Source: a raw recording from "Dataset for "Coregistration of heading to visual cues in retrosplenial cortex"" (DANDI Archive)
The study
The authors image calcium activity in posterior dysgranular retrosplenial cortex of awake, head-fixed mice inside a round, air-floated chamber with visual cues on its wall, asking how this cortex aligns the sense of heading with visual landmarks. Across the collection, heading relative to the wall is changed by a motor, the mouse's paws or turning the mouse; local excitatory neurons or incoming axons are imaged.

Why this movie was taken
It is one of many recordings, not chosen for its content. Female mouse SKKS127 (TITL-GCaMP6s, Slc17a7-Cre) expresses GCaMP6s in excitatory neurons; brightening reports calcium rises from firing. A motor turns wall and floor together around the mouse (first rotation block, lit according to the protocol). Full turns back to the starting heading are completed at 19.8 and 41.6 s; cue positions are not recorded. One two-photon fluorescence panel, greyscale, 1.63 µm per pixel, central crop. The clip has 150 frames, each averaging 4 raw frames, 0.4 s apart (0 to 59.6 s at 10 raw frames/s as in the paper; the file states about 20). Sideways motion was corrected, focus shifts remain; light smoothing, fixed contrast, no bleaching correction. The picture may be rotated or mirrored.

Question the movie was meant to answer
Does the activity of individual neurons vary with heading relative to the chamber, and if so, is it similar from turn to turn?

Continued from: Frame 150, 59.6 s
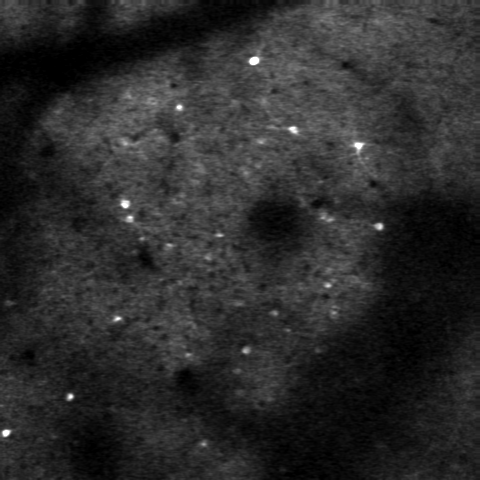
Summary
Excitatory neurons in this retrosplenial patch fire in bursts. Spikes admit calcium, GCaMP6s brightens, and the signal decays over about a second or more as calcium is cleared. Over almost three turns of the chamber, activity passed among small, scattered sets of neurons. A central group was recruited by 8.0 s and mostly quiet by about 12 s. It did not return at a similar phase of the second turn; at 47–51 s the same area was active again, but mostly through different cells.

Above the round shadow, one neuron was bright for much of the movie, fell below half at 34.4 s, and had faded by 59.6 s, when its neighbour was strong. A branched neuron beyond the shadow built up its signal from 56.0 s. These individual time courses fit local firing. The whole patch also brightened by 10–20% at times, as at 23.6, 27.6–28.0 and 50.8 s, probably a shared neuropil calcium rise. Coordinated jumps at 27.2, 46.0–47.6 and 51.6 s are instead brain movement through the focal plane, and a slow drift between about 12 and 22 s also changed the sampled slice. From other work in rats, dysgranular retrosplenial cortex contains directional cells dominated by visual landmarks (PMC6055052); arousal and movement may also drive firing here.

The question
Activity of individual neurons clearly changed while heading changed, but it was not similar from turn to turn. Compared by recorded heading, the average body's response in one turn was essentially uncorrelated with its response in another (about −0.03, 0.06 and −0.02 for the three pairs of turns), no better on the whole than when turns were deliberately misaligned; adding artificial heading-tuned signals to a tenth of the bodies would have raised all three. Individual cells give only partial repeats. The long-bright neuron's neighbour peaked at 41%, 94% and 95% of the three turns. A neuron below the central group responded at about 73% of the first and 61% of the third but was dark in the second. A lower neuron peaked at 80%, 22% and 17%. The long-bright neuron argues against narrow tuning. A small tuned minority, or tuning hidden by focus changes, cannot be excluded with under three turns.

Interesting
1. The active set at 59.6 s partly resembles that at 0.0 s: about half of the bright bodies are shared, including an upper-edge cell and one body of the row. The heading is nearly the same, but the set at about 34 s, at another heading, resembles the end just as much. The fine tissue pattern does not return to its starting state, so a returning focal plane is unlikely. A recurring population state is possible, with or without heading. Low confidence. Many turns with volumetric imaging and a calcium-independent reference would tell.

2. Three evenly spaced bodies lead toward the long-bright neuron at 46.8 s, then follow different courses. They are probably separate, neighbouring neurons with different inputs, but a tilted dendrite remains possible. Moderate confidence. A structural z-stack and single-cell labelling would decide.

3. The lower-edge cell is very bright throughout, and its deepest dips coincide with focal jumps. It may fire persistently, or carry excess indicator or poorly regulated calcium. Its firing is unknown, so confidence in either is low. Targeted electrical recording, plus checking for indicator in its nucleus, would distinguish these.

